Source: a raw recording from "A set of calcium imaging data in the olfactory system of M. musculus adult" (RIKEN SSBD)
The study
Two-photon GCaMP imaging in living adult mice of olfactory sensory neurons (cell bodies and axon terminals) and mitral/tufted cell dendrites in olfactory bulb glomeruli, under controlled nasal airflow and odor presentation. The collection varies airflow rate, odor, dilution, and periodic versus continuous airflow.

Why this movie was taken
It is one trial of a series in which nasal airflow is increased (rates unknown). The tissue is inferred to be mitral/tufted dendrites in glomeruli; the GCaMP variant is not recorded. Artificial sniffing is inferred at one cycle per 0.6 s. Stimulus times are not recorded; onset near 43 s is inferred from other trials. Both panels show the same 509 x 24 µm strip (0.66 µm per pixel). Top: gray fluorescence, fixed contrast, lightly smoothed. Bottom: dF/F against the mean of 36-41 s, 4 µm blur; black no change, red +30%, yellow +80%, white +150% or more, blue -25%, cyan -50%. 264 frames, 0.106 s apart, each the mean of 3 scans, cover 36.0-63.9 s of a 70 s recording. There is no motion or bleaching correction, so tissue shifts can mimic dF/F changes; strong responses may clip.

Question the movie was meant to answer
Does fluorescence in this strip change when nasal airflow is increased, and if so where, when and in which direction?

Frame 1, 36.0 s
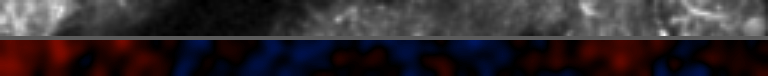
The strip most likely crosses the glomerular layer of the olfactory bulb, where mitral and tufted cells spread their apical dendrites into tufts. There, olfactory sensory axons sharing one receptor type release glutamate onto them, while periglomerular and other local interneurons shape the response through inhibition. Depolarization opens calcium channels and NMDA receptors in the dendrites, and GCaMP reports the resulting calcium with a lag that blurs individual spikes. In other work, many sensory neurons respond to air pressure as well as odorants, so airflow alone can drive glomeruli in time with sniffing. The experiment asks whether stronger flow recruits these dendrites, suppresses them through inhibition, or leaves them unchanged.

At 36.0 s the tissue is near rest. Bright neuropil at one end is separated by a wide dark gap, probably sparsely labelled tissue or a vessel, from a longer stretch containing fine bright processes that look like dendrites. At about half a millimetre, the strip could span several glomeruli, though their borders are unclear. Calcium signal sits modestly above baseline in the bright end neuropil and weakly below it in patches toward the middle. This frame lies within the baseline window, so these differences probably reflect spontaneous or sniff-linked fluctuation, noise or slight tissue movement, rather than a flow response.

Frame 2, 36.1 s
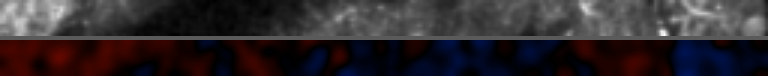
The dendrites stay near rest, with no coordinated calcium response across the strip. The bright end neuropil remains slightly above its baseline mean, as does a smaller patch just before the far-end processes. Because both persist across two frames, they are a little more likely to be slow spontaneous or sniff-linked activity, or a small tissue offset, than pure shot noise.

Among the bright fine processes at the far end, a mixed pattern gives way to a weak, more uniform dip, from about +1% to -4%. A change this small within 0.1 s could be calcium clearing at the tail of a sniff-timed transient: indicator speed depends on the variant, and GCaMP6f, for example, loses half its signal in about 63 ms at body temperature in vitro [PMC5138832]. Noise or slight movement could do the same. The interval is also only about a sixth of the inferred 0.6 s sniff cycle, too short to tell whether any of this follows the airflow rhythm.

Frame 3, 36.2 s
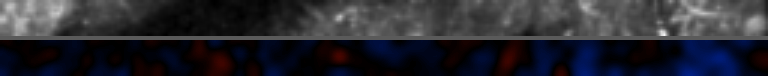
The dendrites are still at rest, with no sign that airflow has recruited or suppressed any glomerulus. The end neuropil has fallen from about +10% at 36.0 s to baseline, and the patch just before the far-end processes has slipped from about +6% to slightly below it. These two places are about 400 µm apart and probably belong to different glomeruli, so falling together could mean that both receive sensory input at the same sniff phase and clear calcium as it ends. The fall is small and spread over 0.2 s, within reach of a fast GCaMP, while the fine structures show no clear displacement. A slight focus change remains possible.

Among the far-end dendrites the weak dip deepens to about -6%. Reduced excitatory drive between sniffs, or interneuron inhibition, could produce it. Whether it returns at the inferred 0.6 s rhythm would help separate sniff coupling from drift, although breathing-linked movement could be rhythmic as well.

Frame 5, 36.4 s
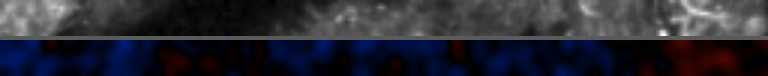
The far-end dendrites have moved from slightly below to slightly above baseline, while the bright end neuropil has slipped below it; the middle stretch is mostly a little low too. The far-end rise appears in patches at 36.3 s and spreads across most of the dendritic cluster by 36.4 s, reaching only about +4%. GCaMP can brighten this fast when calcium enters, so a small burst of glutamatergic drive from sensory axons, timed to a sniff, is possible here.

The opposite signs at the two ends could mean that different glomeruli are driven at different sniff phases, or that interneurons inhibit one while another is excited. The end neuropil has declined steadily from about +10% at 36.0 s to a low of -8% at 36.3 s, and is already recovering at 36.4 s; a third of a second is not too fast for calcium clearance. A small focus change could still contribute. Both changes remain small and precede the inferred stimulus, so they are not evidence of a response to increased airflow. A matching reversal over the next 0.3 s would favor a rhythm, neural or mechanical.

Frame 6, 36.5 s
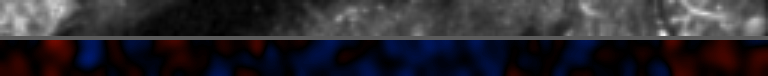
The end neuropil has recovered from its dip to slightly above baseline, while the far-end dendrites stay weakly elevated in a patchier pattern and the middle stretch remains a little low. With both ends now above baseline together, strict opposition is ruled out, but a time lag is not: the far-end dendrites turned upward and crossed baseline first, and the neuropil followed about 0.1-0.2 s later. Glomeruli driven at different moments of one sniff would look like this.

The neuropil's fine bright features brighten without an obvious sideways shift, which argues against lateral movement, though a small change in focal depth or noise could still do this. A brief glutamatergic input from sensory axons could also raise dendritic calcium this quickly. The sequence of high at 36.0 s, low at 36.3 s and high again now would roughly fit the inferred 0.6 s sniff cycle, but a single small swing cannot establish sniff coupling. The dendrites are probably still fluctuating at rest.

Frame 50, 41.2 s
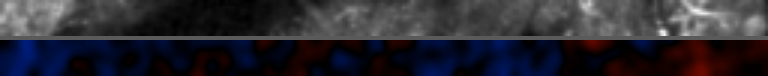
The dendrites still show no lasting recruitment or suppression, but their calcium follows a regular sniff-like rhythm. Between 36.4 and 41.2 s the far-end dendrites peak nine times, 0.60 s apart, matching the inferred artificial sniff. Each far-end peak is followed about 0.2 s later by one in the end neuropil, its flank and the patch before the far-end processes, and after a similar delay by a weaker rise in the middle. The last cycle shows this: the neuropil is up at 40.8-40.9 s and the middle at 41.0 s, then the far-end dendrites rise as the neuropil dips at 41.2 s.

The timing changes abruptly at borders along the strip, as expected if neighbouring glomeruli are driven at different sniff phases. In other work, most tufted cells and a minority of mitral cells imaged with GCaMP6f lock to sniffing without odor [PMC7378796]. Whole territories brighten and dim together without matching sideways movement, and the dark gap hardly varies. One rigid movement would not easily give three phases, though a depth-dependent focus shift is not excluded. Any airflow response must outlast or exceed this swing, which reaches about 10% in the neuropil.

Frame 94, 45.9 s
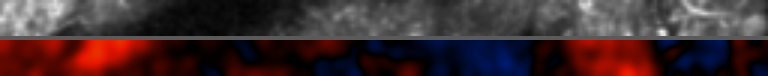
Stronger input abruptly recruits two groups of mitral/tufted dendrites, and their calcium is already falling by 45.9 s. A single prelude comes first at 42.6-42.7 s: the end neuropil reaches about +27%, beyond any resting swing, while its flank and a bounded stretch before the far-end processes rise about 10%. The next cycle is nearly flat. From 43.6 s all three climb within about 0.3 s, the neuropil and flank reaching about +60% at 44.5 s and the bounded stretch +45% at 45.0 s. The far-end dendrites make one or two enlarged sniff peaks, up to +14%. By 45.9 s about 13-22% remains in the three main territories.

The bounded stretch is about 52 µm wide with sharp edges, suggesting one glomerulus, whose dendrites share input from one receptor type. Its neighbours stay near baseline and fine processes hold their places, so movement is an unlikely cause. The timing fits increased airflow from about 43 s, probably through pressure-sensitive sensory axons releasing more glutamate. Sniff-timed peaks ride on the plateau as if calcium does not clear between them; the flank's peak at 45.7 s is one of these, on the decline. The middle is only 2-3% lower, too little to establish inhibition.

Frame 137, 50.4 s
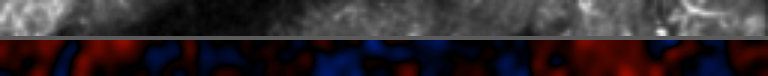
The dendrites return to rest over about four seconds, fastest in the end neuropil and bounded stretch and slowest in the flank. Averaged over sniff cycles, at 46.8-48.0 s the flank still holds about +17% while the other two hold about +7%; by 49.2-50.4 s all are within 4% of baseline. The flank shows sniff-timed peaks of about +25% at 46.9 and 47.6 s that shrink cycle by cycle, so it keeps being driven at each sniff while the drive weakens. Its slower decline, beside a neuropil peaking in step with it, supports a separate glomerulus or a different mix of mitral and tufted dendrites.

The airflow step may have ended, or sensory axons may have adapted or been presynaptically inhibited during continued flow; without stimulus times these cannot be separated. In other work, glomerular habituation to a 30 s odor arose mainly in the sensory neurons themselves [PMC4585128]. The bounded stretch had reached baseline by 49.8 s, so its rise to about +9% at 50.4 s is a single bump close to the size of a resting peak, not a residue of the response. The far-end rhythm continues unchanged.

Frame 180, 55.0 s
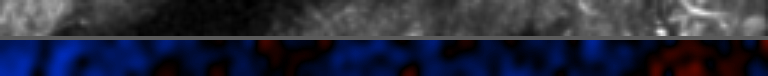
The dendrites have lost the remaining excitation, and the end neuropil and flank now sink slowly below their pre-stimulus level. Averaged over sniff cycles both start near baseline at 50.4 s and reach about -6 to -7% by 54-55 s, while the bounded stretch lies only about 2% low and the far-end dendrites stay within 1-2% of baseline.

The phase-shifted swing continues: the end neuropil is low at 54.5 s, recovers by 54.7-54.8 s as the far-end dendrites dip, then falls again as they rise by 55.0 s. It now outlives the strong response with similar timing to that before it, so it does not depend on it.

The middle stays about 4% low throughout, which could be bleaching or drift. The loss in the neuropil and flank grows while the middle holds steady, so uniform bleaching does not explain it. Lower glutamate release after adaptation, or lingering inhibition, could. The tissue has also slid by somewhat under 1 µm, enough to deepen the dip along the neuropil's slanted edge but not to dim its whole width.

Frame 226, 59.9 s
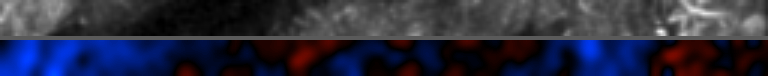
The dendrite groups that responded around 44 s step down together to below their pre-stimulus level. Around 57-57.5 s the end neuropil drops from about -10% to -18%, the flank from -8% to -14% and the bounded stretch from about -3% to -11%, while the middle and far-end dendrites stay near baseline. The low territory in the bounded stretch has nearly the same borders as its earlier excitation, so the loss follows the glomeruli that airflow probably drove.

Their sniff-timed swing also weakens after the step, most clearly in the neuropil and flank, whereas the far-end rhythm keeps its size. Losing standing calcium and sniff-locked swing together fits less glutamate release from the same sensory axons, through lower airflow, adaptation or presynaptic inhibition; postsynaptic inhibition is also possible. Bleaching should not arrive as a step. Slow displacement, about 1 µm by now, probably adds the stripes in the neuropil, the focal dip near a bright process and the raised patch at the middle's border with the dark gap, but not the broad loss.

The middle brightens to about +7% at 59.7 s, an unusually large sniff-timed peak, while the far-end dendrites are low. No renewed airflow excitation is evident.

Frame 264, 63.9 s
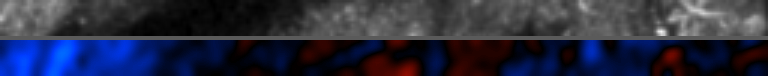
The dendrites finish the movie without renewed excitation, and all the groups that responded earlier remain below their pre-stimulus level. From 59.9 s the end neuropil averages about -16%, its flank -13% and the bounded stretch about -9%, while the far-end dendrites stay at baseline. In the last half second the bounded stretch climbs briefly to about -4% and slips again; this is within its usual cycle-to-cycle variation, so it is not a recovery.

The dips that run in stripes parallel to the neuropil's slanted edge, and the focal dip beside the bounded stretch's bright process, are probably sharpened by slow displacement of about 1 µm. A shift this small does not account for the broad loss in three territories; weaker glutamate release or lingering inhibition could, and a focus change confined to them is less likely because their fine texture persists.

The phase-shifted swing continues: far-end dendrites fade after 63.5 s as the middle rises to a peak near 63.8 s. Overall, the likely flow response is a transient calcium rise in two regions, followed by a lasting, region-specific fall whose cause, adaptation, lower flow or inhibition, is unresolved.

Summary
Olfactory sensory axons excite mitral/tufted dendrites within glomeruli, and the resulting calcium entry brightens GCaMP. In other work, many of these axons also respond to pressure, so airflow alone can drive glomeruli. From 36.0 to about 42.4 s the dendrites swing by up to about 10% at a steady 0.60 s, with the far-end dendrites, the end neuropil group and the middle each peaking about 0.2 s apart. A single prelude at 42.6-42.7 s lifts the end neuropil to +27% and its flank and a bounded stretch about 52 µm wide by about 10%. From 43.6 s all three rise within about 0.3 s, the neuropil and flank peaking near +60% at 44.5 s and the bounded stretch at +45% at 45.0 s. They halve by about 45.5-46 s and are near baseline by 50 s, the flank last. The neuropil and flank then sink, and around 57-57.5 s all three step down to about -10 to -20%, where they largely stay to 63.9 s.

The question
Yes for where, when and direction; the link to airflow is not proven. Fluorescence rises transiently from 43.6 s in the end neuropil, its flank and the bounded stretch. The far-end dendrites show only a few enlarged sniff peaks, up to +14%; the middle shows no rise. The timing fits the inferred onset near 43 s, but stimulus times and a constant-flow trial are missing. The later dimming occupies the same regions that responded. A slow slide of about 1 µm sharpens some edges, but neither it nor uniform bleaching explains the broad loss. Whether it is suppression, adaptation or reduced flow cannot be told here.

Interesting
1. The prelude at 42.6 s lapses for one cycle before the strong rise at 43.6 s. It exceeds every resting swing in the neuropil, so a first, partial sniff at higher flow, or a pause as the flow switches, is plausible. Moderate confidence that it is real, low about its cause; align repeated trials to valve and pressure signals.

2. Sniff timing changes abruptly at borders, and the end of the far-end dendrites' territory matches the edge of the bounded response. Glomeruli probably have their own sniff phase, and the flank outlasts both the neuropil and the bounded stretch. Fairly confident of these differences, less of their cause; image axon terminals and dendrites together while stepping flow, then block GABA-B receptors.

3. After the step near 57 s, the responding regions lose standing calcium and, most clearly in the neuropil and flank, much of their sniff swing, while the far-end swing is unchanged. Weaker sensory input would do both. Moderate confidence; record flow throughout, and add a calcium-insensitive red marker, motion correction and trials without a flow increase to exclude focus changes.

